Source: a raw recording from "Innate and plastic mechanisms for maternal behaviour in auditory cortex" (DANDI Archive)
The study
Mouse pups away from the nest emit ultrasonic distress calls, and virgin females can learn to retrieve them while co-housed with a mother and litter. The authors image calcium in excitatory or inhibitory auditory cortex neurons of female mice during pure tones, recorded pup calls and calls morphed faster or slower. They ask how much sensitivity to pup calls is innate, and how pup experience and oxytocin shape it.

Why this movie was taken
It is one of many recordings, from a C57BL/6 pup-naive virgin never co-housed with pups, on day 1 of 3 consecutive imaging days; these animals control for repeated call exposure under the microscope. Pup calls with changed inter-syllable intervals were played, but sound times are not stored. One grey panel shows in vivo two-photon imaging of a calcium indicator (type not recorded) in excitatory neurons; cells brighten as calcium rises with firing. The clip covers 58.62 s, 230 frames about 0.26 s apart, from raw frames 762-995 of 1220. A 5-frame (1.3 s) running mean and smoothing blur brief events; fine flicker is photon noise. Contrast is fixed; motion and bleaching are uncorrected. Scale and orientation are unknown. The excerpt was not chosen for its content and may be uneventful.

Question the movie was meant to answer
Which excitatory neurons, if any, change brightness while tempo-morphed calls are played to a naive female, and when?

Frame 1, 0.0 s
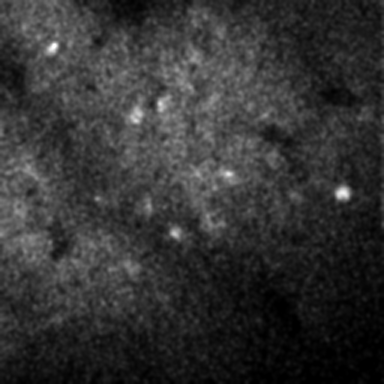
Excitatory neurons of auditory cortex lie here in a mesh of dendrites and axons, the neuropil, which carries much of the diffuse indicator signal. When such a cell fires, voltage-gated channels admit calcium, the indicator binds it and the soma brightens within a fraction of a second, then fades over roughly a second as pumps and buffers clear the calcium. Thalamic and local excitatory input drives these cells, while inhibitory interneurons curb them, so in other recordings from auditory cortex a sound recruits only a sparse subset. Changing the gaps between pup-call syllables tests whether a female without pup experience already has cells tuned to the natural rhythm.

At this moment only a handful of compact cell bodies stand out: one isolated round soma, a close pair of neurons, and a few smaller spots that could be somata or processes cut by the focal plane. Most other neurons blend into the neuropil, as expected if their calcium is low. One frame cannot separate firing from strong indicator expression or chronically raised calcium in an unhealthy cell; only later change can. Dark gaps in the neuropil are probably blood vessels, and the wider dim area probably reflects weak expression or poor optical access, so silence there means little.

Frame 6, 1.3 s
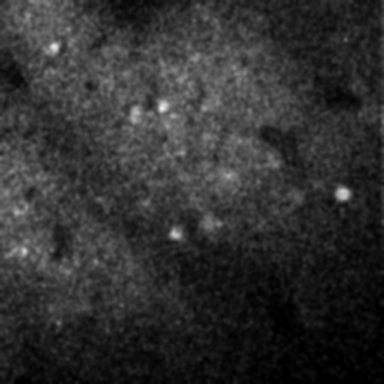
Several excitatory neurons are probably clearing calcium left by firing before the clip began. One neuron of the close pair, the small bright spot in the central neuropil and two faint bodies near the dim region lose roughly a quarter to more than half of their brightness above background within 1.3 s, while a small soma at that region's edge stays bright. Neuropil texture keeps its pattern, so a large depth shift is an unlikely cause; the dark vessel's thin side arm is a fixed structure that photon noise hides or reveals. Residual calcium leaving cells at different rates fits better, although their earlier firing was not seen.

The isolated soma peaks near 0.5 s and has lost about a fifth by 1.3 s, so its calcium is changing rather than steadily high. The best candidate for a fresh rise is a small spot beside another dark gap, in the neuropil farthest from the isolated soma: it emerges by about 0.5 s and is still bright. It could be a firing neuron or a process; a decay over the next second would support a brief calcium event.

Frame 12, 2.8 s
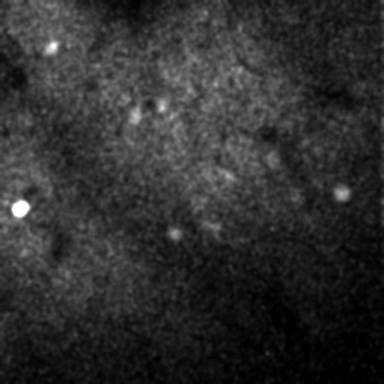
One excitatory neuron now fires strongly, probably in a burst of action potentials that brings calcium in faster than pumps and buffers remove it. Its soma, a faint ring at 1.3 s, brightens steadily in place and saturates the display by about 2.6 s, with no decay yet. The ring fits an indicator largely excluded from the nucleus; the centre fills in last, probably through saturation and out-of-focus light. Frame averaging stretches the rise, so the true onset may be sharper. Depth shift cannot easily explain it, because the adjacent dark gap and the surrounding neuropil keep their pattern. Without sound times, a call response and spontaneous firing remain equally open.

A neuron beyond the close pair, away from the isolated soma, begins to brighten about a second later: after dimming until 2.3 s, it gains roughly 70% by 2.8 s, so a second burst may be starting. The small spot near the first neuron fades by about 1.8 s, which fits a brief calcium rise there. The isolated soma keeps dimming to about 2.5 s, probably clearing calcium.

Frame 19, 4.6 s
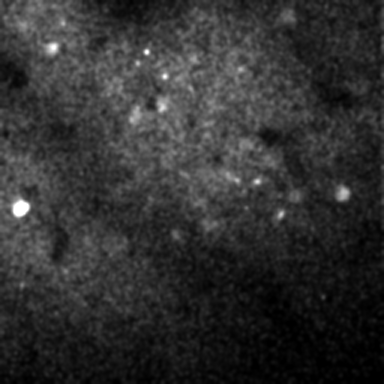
The neuron beyond the close pair probably completes a burst while the first neuron is still loaded with calcium. Its soma peaks near 3.6 s at more than twice its level of 2.3 s, with a small saturated core, and has lost over a quarter of that by 4.6 s. The first neuron stays saturated, about 2 s after reaching the display limit; continued spiking, slow indicator unbinding or a decay hidden above the limit could each explain this. The small soma at the edge of the dim region falls to under half, as expected if it is clearing earlier calcium. The isolated soma shows only a slight rise near 3.6 s.

From 3.6 to 4.4 s several points much smaller than somata brighten across the central neuropil, with a short beaded streak among them. These are probably dendrites or axons, cut across or running briefly in the plane, that gain calcium at nearly the same time. They start a few tenths of a second apart, and neuropil texture stays in place, so activity explains them better than a sustained depth shift. A brief jolt of the tissue remains possible; a decay with the vessel unchanged would favour calcium.

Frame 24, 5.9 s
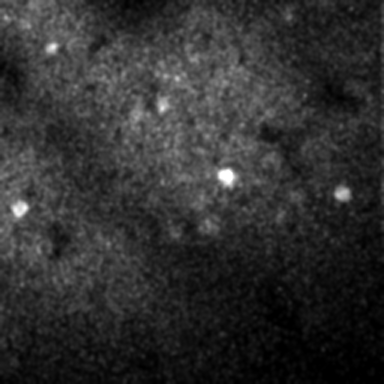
A second excitatory neuron, in the central neuropil, now probably fires a burst while the first one recovers. Its soma emerges at about 5.1 s where the beaded streak had been, and saturates the display by about 5.6 s, with no decay yet. A cell sliding into focus is unlikely, because no comparably bright soma appeared here earlier and the surrounding texture stays in place. The process-like points fade within about a second of their peak, which fits brief calcium signals, although their duration is close to the averaging window. The beaded streak may belong to this neuron, but its path cannot be traced.

The first neuron drops out of saturation from about 4.9 s, its centre dimming before its rim, so spiking has probably slowed and pumps are clearing calcium. Its fall, following its own rise in place, strengthens the firing interpretation. The isolated soma gains about a third between 4.4 and 5.6 s and then dims slightly, so it probably fires modestly in the same second as the second neuron. Shared drive and coincidence are both possible, and without sound times neither can be tied to a call.

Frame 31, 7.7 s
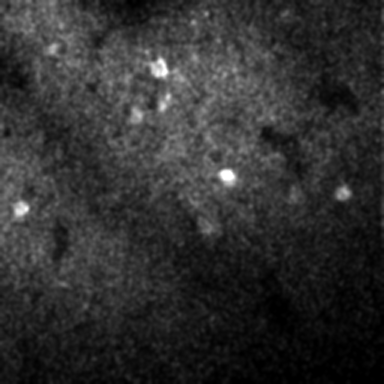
A third excitatory neuron, beside the close pair in the central neuropil, probably begins a burst. Its soma is barely detectable at 7.2 s, patchy at 7.4 s and near the display limit by 7.7 s, with a darker centre that fits indicator excluded from the nucleus. The steep rise far exceeds its neighbours' changes and the tissue texture stays in place, so calcium entry is a better explanation than refocusing. Two tiny points beside this soma brighten from about 6 s, before the soma itself; they could be dendrites gaining calcium first, but their parent cell is unknown. A later decay of the soma would support firing.

The second neuron's saturated area is largest around 6.4-6.7 s, then shrinks slightly, so calcium clearance may be starting to outpace entry. The first neuron's recovery was interrupted: its centre fills in again from 6.1 s and dims by 7.7 s, perhaps reflecting renewed spiking. The isolated soma falls by roughly a quarter from 5.9 to 7.7 s, as expected if it is clearing the calcium from its modest rise.

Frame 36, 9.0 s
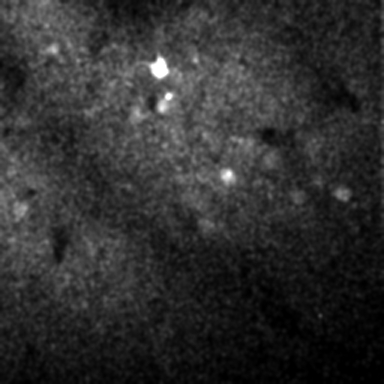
The third neuron now probably completes a strong burst while the first two clear their calcium. Its darker centre fills by 8.2 s and the soma stays saturated to 9.0 s, with no decay yet. Short stubs and a thin side process now stand out from it, probably dendrites made visible by calcium spreading or entering there. A spot much smaller than a soma, at the tip of the nearer cell of the close pair, brightens from 7.9 s to the display limit by about 8.4 s. Its matching rise suggests a dendrite of the third neuron cut across the plane, but a separate neuron or process is possible.

The second neuron's saturated core shrinks steadily, and the first fades to a dim, patchy body, which supports firing in both. The isolated soma and the neuron beyond the close pair have also dimmed since their earlier rises. Because the third neuron climbs while these four fall, at different rates and with the neuropil in place, the decline is better read as calcium clearance in each cell than as one loss of focus. The staggered peaks still argue against one shared event.

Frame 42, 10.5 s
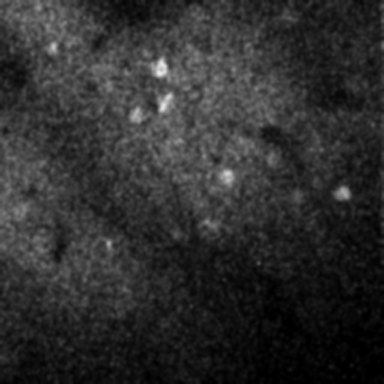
The third neuron is now clearing its calcium, probably because its burst has ended and extrusion outpaces entry. Its soma leaves saturation from about 9.2 s, centre first, and by 10.5 s is a dimmer ring around a dark middle, as expected for indicator excluded from the nucleus. Its thin side process fades into the neuropil earlier, consistent with faster clearance in a thin dendrite. This decay in place strengthens the firing interpretation.

The small spot dims in step, which fits a shared calcium event. However, it now joins the nearer cell of the close pair as a short streak, so it may instead be that cell's dendrite. The second neuron also keeps dimming, and the first nearly merges with the neuropil.

Against this decline, the isolated soma gains almost half between about 9.2 and 10.5 s. The neuropil around it stays in place and its nearest neighbours show no comparable rise, so a modest new calcium entry is the likelier cause. The farther cell of the pair changes too little to count as a response.

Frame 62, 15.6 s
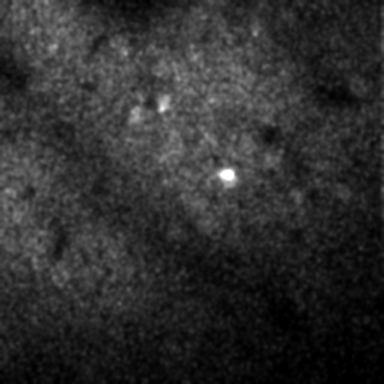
The second neuron, in the central neuropil, probably fires a new burst after clearing most of the calcium from its first. Its soma dims to a faint patch by 13.8 s, regains a small bright point by 14.8 s and saturates the display by 15.6 s, with no decay yet. The close pair stays visible with no comparable rise, so focus alone is unlikely to explain this. The bright core sits to one side of a dimmer body, so uneven loading of the soma or an overlapping process may contribute. Two bursts about 10 s apart could reflect repeated sound drive or spontaneous firing.

The third neuron fades gradually and almost merges with the neuropil by 14.8 s, fitting continued calcium clearance. The isolated soma does the same after 10.5 s, falling smoothly nearly to background with a time constant of about 2.4 s, so it is probably clearing its calcium without much new spiking. Near the far gap, a spot much smaller than a soma brightens to about 11.3 s and is gone by 13 s; it is probably a process with a brief calcium signal, because no nearby soma follows it.

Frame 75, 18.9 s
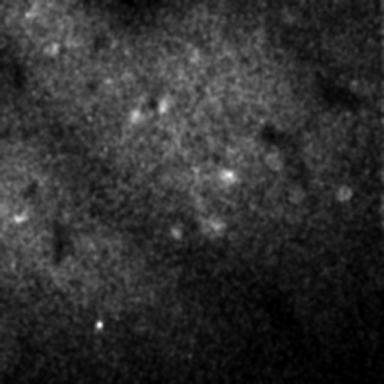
The second neuron has probably stopped bursting and is now clearing calcium. Its saturated core is largest near 16.1 s and shrinks from about 16.6 s, leaving a small bright core in a dim body by 18.9 s. A rise and fall in place, like its first, strengthens the case for repeated bursts in one cell.

Several other cell bodies brighten between about 17.9 and 18.9 s: two at the edge of the dim region, and the isolated soma, which climbs from near background to a clear ring. Faint neighbouring rings near the side-armed vessel change little, and neuropil texture stays in place, so these are more probably modest calcium rises than cells moving into focus. Their closeness in time allows shared synaptic drive but does not show it.

A spot far smaller than a soma grows within the dim region from 17.4 s and is near its brightest by 18.9 s. A compact patch also appears near the far gap, at the edge of the first neuron's position, from about 18.4 s. Either could be a firing cell's process; a decay to follow would favour firing.

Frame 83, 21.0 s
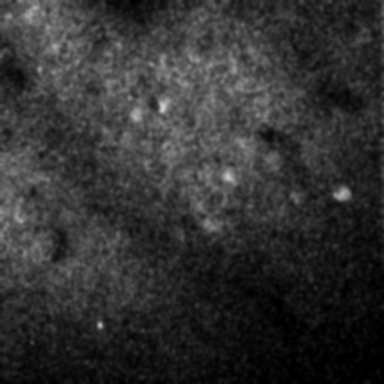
The isolated soma now probably fires a burst, its largest rise since the first seconds of the clip. It was a dim ring at 18.9 s, its centre fills between 19.2 and 19.7 s, and it peaks near 20.0 s with little loss by 21.0 s. The rise happens in place while the neighbouring rings near the side-armed vessel stay faint, so focus is an unlikely cause. The ring fits indicator excluded from the nucleus, so this cell looks healthy. From about 20.7 s it looks lopsided; since surrounding tissue does not shift, uneven calcium, an overlapping process or photon noise may be responsible.

The second neuron keeps clearing calcium, its core dimming gradually. The spot in the dim region loses about half its brightness after 19.5 s, the compact patch near the far gap dims by about 20.2 s, and the two bodies at the edge of the dim region fade, one nearly to background. Each falls after its own peak, as expected for calcium clearance, which supports brief activity in all four.

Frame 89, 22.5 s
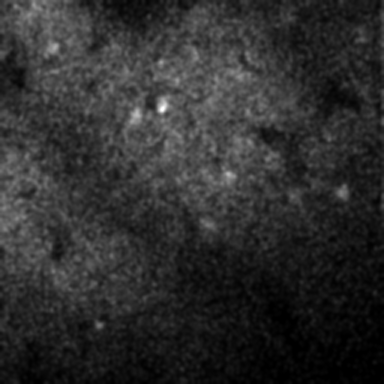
The isolated soma is now probably clearing the calcium from its burst, with pumps and buffers outpacing entry. It dims steadily in place from 21.0 s, losing about 40% by 22.5 s to leave a small, faint, uneven body. The neuropil around it keeps its texture, so this decay supports the earlier burst. The second neuron also keeps fading, as does the small spot in the dim region.

Against this general dimming, one cell of the close pair, beside the small dark gap, gains a bright core that nears the display limit by about 22.0 s and holds. Its partner elongates but does not brighten comparably. The gain is modest, and the core had reached similar brightness at moments earlier in the clip, so a small calcium rise and noise around a steadily bright cell are both plausible. The core fills only one side of the cell, which may reflect an overlapping process or indicator held unevenly in the soma.

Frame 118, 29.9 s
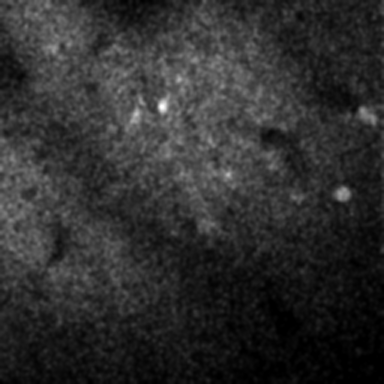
The isolated soma probably fires another burst, about 8 s after the last. It stays a faint body through 26.1 s, brightens clearly by 27.4 s, peaks near 28.2 s and has lost about a quarter by 29.9 s, so clearance has begun. The fainter body between it and the side-armed vessel is clearest near 25-26 s, before this rise, and the surrounding neuropil stays in place, so a shared focus change does not explain either. That fainter body's small, separate rise could be weak activity of its own.

Another probable neuron emerges farther along the same side, beside a broad dark gap: faint at 28.4 s, two-lobed and near its brightest from 29.4 s. It is probably starting to fire, alone or together with an adjoining process; its decay will help decide.

The bright core in the close pair persists for over 7 s without clear decay, which weakens my suggestion of a brief calcium rise and favours sustained calcium or strong expression. The second neuron settles to a dim spot.

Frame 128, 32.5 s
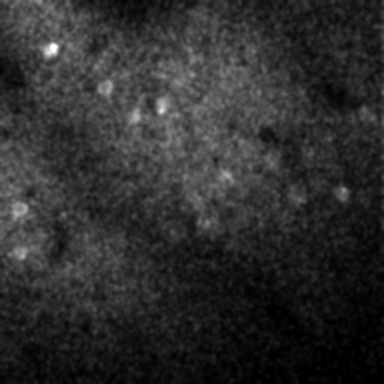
The neuron beyond the close pair probably begins a new strong burst. Its soma is not distinct from its surroundings at 32.0 s but reaches the display limit by 32.5 s, far exceeding its neighbours' changes. A faint ring-shaped soma between it and the close pair appears almost simultaneously, which could reflect shared drive.

Slightly earlier, two cells near the far gap brighten. The lower one emerges at about 31.0 s; the upper one, clear as a ring by 31.7 s, lies exactly where the first neuron burst at the start of the clip, so that neuron probably fires again, more weakly. Its ring-shaped soma around a dark centre fits indicator excluded from the nucleus and a calcium load well below the display limit. The neuropil stays in place, so both are more probably active than newly focused.

The isolated soma dims gradually from 29.9 s, supporting calcium clearance after its burst. The two-lobed body loses about half its brightness, which fits a brief calcium event. The close pair's bright core dims slightly by 32.5 s while its partner stays visible, a change within its usual fluctuation.

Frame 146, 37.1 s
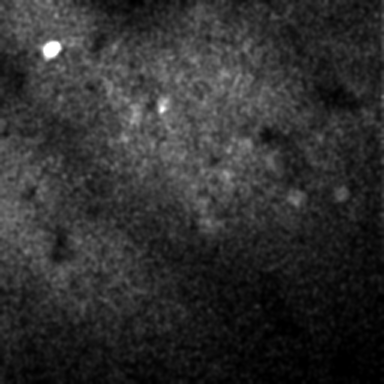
The strongly firing neuron beyond the close pair probably fires in at least two bouts, the second starting before calcium from the first has cleared. Its saturated soma enlarges by 33.3 s, shrinks between 34.0 and 35.8 s, then expands again by 36.3 s and is largest at 37.1 s. Its bright core never leaves saturation, so the true calcium peaks are hidden.

The ring-shaped soma between it and the pair is brightest near 33.3 s and mostly gone by 34.8 s, so it probably had a brief, weak response. The two cells near the far gap, including the first neuron, fade over the same period. Each returns toward background after its own rise while the neuropil stays in place, which fits calcium clearance.

The body between the isolated soma and side-armed vessel more than doubles to about 34.6 s, then dims, while the isolated soma shows no matching rise. That favours a modest calcium event in this cell alone. The close pair's core remains bright at 37.1 s, so its slight earlier dimming was not a lasting calcium decay.

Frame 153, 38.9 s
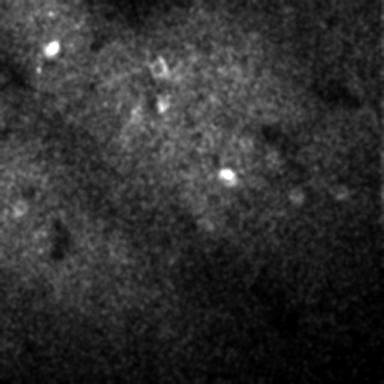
The second neuron, in the central neuropil, probably fires a third burst. Its soma is only a dim patch at 37.9 s, has a small bright core by 38.4 s and saturates the display by 38.7 s, with no decay yet. Its core again sits to one side of a dimmer body, as in the second burst. The bursts fall about 10 s and then 23 s apart, so they show no regular rhythm, and sound drive and spontaneous firing both remain possible.

The third neuron rises almost together with it, from about 38.1 s, and is a sharp ring around a dark centre by 38.9 s at roughly three times its earlier level. The first neuron, beside the far gap, also brightens faintly over the same second, and a small spot near the strongly firing neuron appears. The neuropil stays in place, so these are probably near-coincident calcium rises; shared input is the simplest link, though chance overlap cannot be excluded.

The strongly firing neuron's saturated core shrinks by about half, suggesting clearance after its latest bout. The close pair's core softens and broadens within its usual fluctuation.

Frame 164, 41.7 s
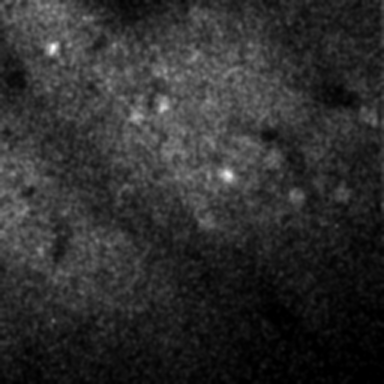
The second neuron probably ends its third burst, so calcium clearance now outpaces entry. Its saturated area is largest near 39.7 s, shrinks from about 40.2 s and is a small bright core in a dim body by 41.7 s. This third rise and fall at the same place makes a cell drifting through focus unlikely. The strongly firing neuron also keeps clearing, its core shrinking to a small point.

The third neuron completes a second, weaker burst. It peaks near 39.7 s at about half the display height of its first, its dark centre fills, and it loses over half by 41.7 s. That rise and smooth decay fit calcium entry and clearance, and the two neurons peak together. The first neuron, beside the far gap, fades after about 39.2 s and shows a second small rise near 41.5 s. By 41.7 s the body beside the broad dark gap begins to brighten again.

A tiny spot between the strongly firing and third neurons appears from about 39.7 s and fades after 41.0 s. It could be a brief dendritic signal, but its duration resembles the averaging window, so a single bright raw frame could explain it.

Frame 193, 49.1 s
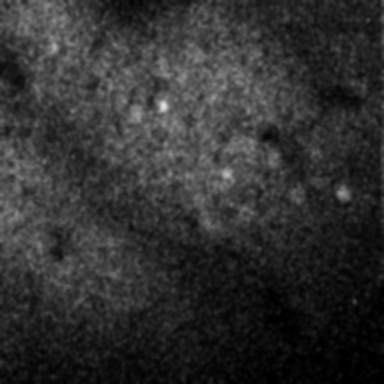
The isolated soma probably fires again, roughly 20 s after its last clear burst. It is faint at 44.3 s, almost lost at 45.6 s, returns as a dim ring by 46.6 s and is a bright, round body by 47.9 s, then dims by 49.1 s. The rise is better explained by calcium entry than refocusing, because the body between this cell and the vessel stays faint and the neuropil keeps its place. Its bursts are unevenly spaced, so they show no simple rhythm.

The two-lobed body beside the broad dark gap has a second event, brightest near 42.5 s and nearly gone by 45.8 s. Its rise and slow fall, like those of 12 s before, make it a probable neuron that fires weakly.

The second neuron and the strongly firing neuron beyond the close pair keep bright cores at 43.0 s and drop by 44.3 s. Calcium clearance probably continues in both; the shared step could mean that low-rate spiking stopped in each at about the same time. The close pair's bright core persists, again favouring sustained calcium or strong expression over a brief response.

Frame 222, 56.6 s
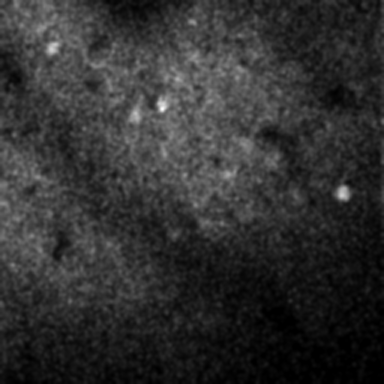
The strongly firing neuron beyond the close pair probably fires another bout, about 14 s after its last. Its soma grows from a faint point at 49.1 s to a patchy body at 50.4 s, saturates its core near 51.2 s, then dims slowly to 55.3 s, as expected when calcium clearance outpaces entry. The close pair does not rise with it.

Just before, a previously undetected neuron at the edge of the dim region lights up as a ring from about 49.1 s, peaks near 49.9 s and is mostly gone by 51.7 s, a probable brief burst. The small soma farther along that edge follows, peaking near 51 s and again near 54 s. Their staggered times favour firing over one depth shift. Tiny points beside the close pair, clearest near 51.7 s, last about 3 s, and a dotted line of points below the strongly firing neuron shows near 50 s; both are probably processes gaining calcium.

The isolated soma falls to a faint body by 53.2 s, returns as a dim, broad disc at 54.0-54.8 s, then brightens further by 56.6 s without decay yet, probably two bouts in quick succession. The second neuron shows only a slight rise near 50 s, then fades to a dim spot.

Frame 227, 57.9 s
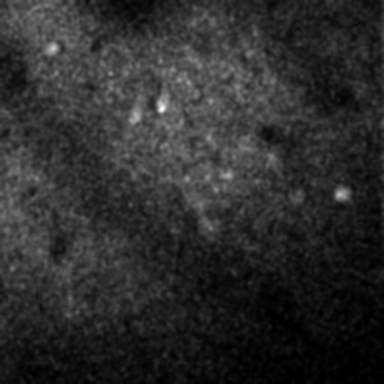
The isolated soma probably ends its latest burst, so calcium clearance begins to outpace entry. It stays bright and round to about 57.3 s, then loses roughly a quarter by 57.9 s. The neuron beyond the close pair also dims slightly after its latest bout.

The remaining changes are too small to count as shared firing. The body at the edge of the dim region and the faint ring between the isolated soma and vessel become only slightly clearer, within their usual fluctuation. Both cells of the close pair show faint tails on the same side, probably the bases of dendrites running near the optical section; the bright core itself barely changes. A thin streak near the far gap, visible from about 57.1 s and weaker by 57.9 s, is probably a process, and a brief dendritic calcium signal is possible.

The second neuron remains a dim spot, with no new burst. No soma starts to fire over this second, and without sound times the activity cannot be assigned to calls.

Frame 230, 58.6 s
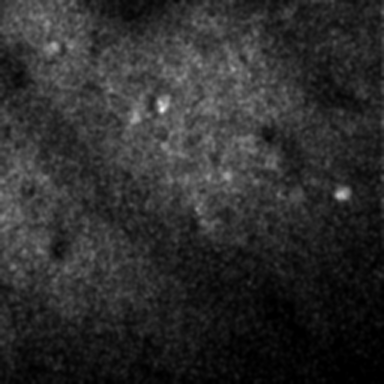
The neuron beyond the close pair probably keeps clearing calcium from its latest bout: its soma dims in place from a compact bright body at 57.9 s to a faint, patchy one at 58.6 s. The neuropil keeps its texture, so the loss is more probably calcium than focus.

The isolated soma holds its brightness after its earlier drop of about a quarter, so its clearance has paused; residual spiking or slow indicator unbinding could hold it up. The close pair's tails look shorter and the cell with the bright core looks broader, but both changes are small against photon noise and say little about firing. The streak near the far gap is gone by 58.1 s, as a brief signal in a process would be, though its short life is close to the averaging window. No neuron begins a clear new burst, and the second neuron remains a dim spot.

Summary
Auditory cortex excitatory neurons fire when excitatory input outweighs inhibition. Calcium enters during spikes, the indicator brightens, and pumps then clear it. Here activity was sparse and mostly staggered: five neurons gave strong rises and falls in place, several others gave weaker ones, and most stayed within the neuropil's glow.

The first neuron rose from 1.3 to 2.6 s, recovered by about 9 s and brightened weakly near 32 and 39 s. The second, in the central neuropil, probably burst near 5-6, 15.6 and 38.7 s. The third, beside the close pair, peaked near 8-9 s and more weakly at 39.7 s. The isolated soma was high at 0.5 s and brightened near 5.6, 10.5, 20, 28, 48 and 54-57 s; the neuron beyond the close pair did so near 3.6, 33, 37 and 51 s. After a burst, brightness usually fell with a time constant of roughly 2-3 s. Neuropil texture stayed in place throughout, so lasting depth shifts explain little; vessel outlines flickered mainly with photon noise.

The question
The movie answers this partly. It shows which neurons changed and roughly when, as listed above. Weaker rises came from a neuron at the dim region's edge (49.9 s), a body beside the broad dark gap (29.5 and 42.5 s), a ring beyond the close pair (33.3 s) and the body between the isolated soma and vessel (34.6 s). Some rises nearly coincided, as in the second and third neurons at 38-40 s, but cell bodies as a group overlapped no more than chance predicts. It does not show whether calls caused any burst or which tempo mattered, because sound times are missing. One naive animal without a comparison also cannot separate innate sensitivity from spontaneous firing.

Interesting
1. A few neurons burst repeatedly at uneven intervals (10 then 23 s in the second neuron) while their neighbours stayed quiet. In another recording of the same field that day, cells at the positions of the first and second neurons, the isolated soma and the neuron beyond the pair were active again, while the third was nearly silent. They may be especially excitable or share a stimulus preference; in awake rats, sounds drive high firing rates in under 5% of auditory cortex neurons at any instant (PMC2214813). Repetition is fairly certain, its cause unknown. Aligned sound times and silent trials would test this.

2. A spot much smaller than a soma, beside the close pair, rose and fell with the third neuron at 7.9-10.5 s. It may be that neuron's dendrite, carrying calcium from back-propagating spikes, or a dendrite of the nearer paired cell. Confidence is low. Tracing processes in a volume stack and faster imaging would decide.

3. One cell of the close pair kept a bright core all through the clip, slightly brighter after about 22 s, with no clear transient. It was equally steady in the other recording of that day, and a probable match on day 2 was steady and very bright. Strong expression, lasting high calcium or poor health fits better than a response to sound. A calcium-insensitive second fluorophore would help separate these.

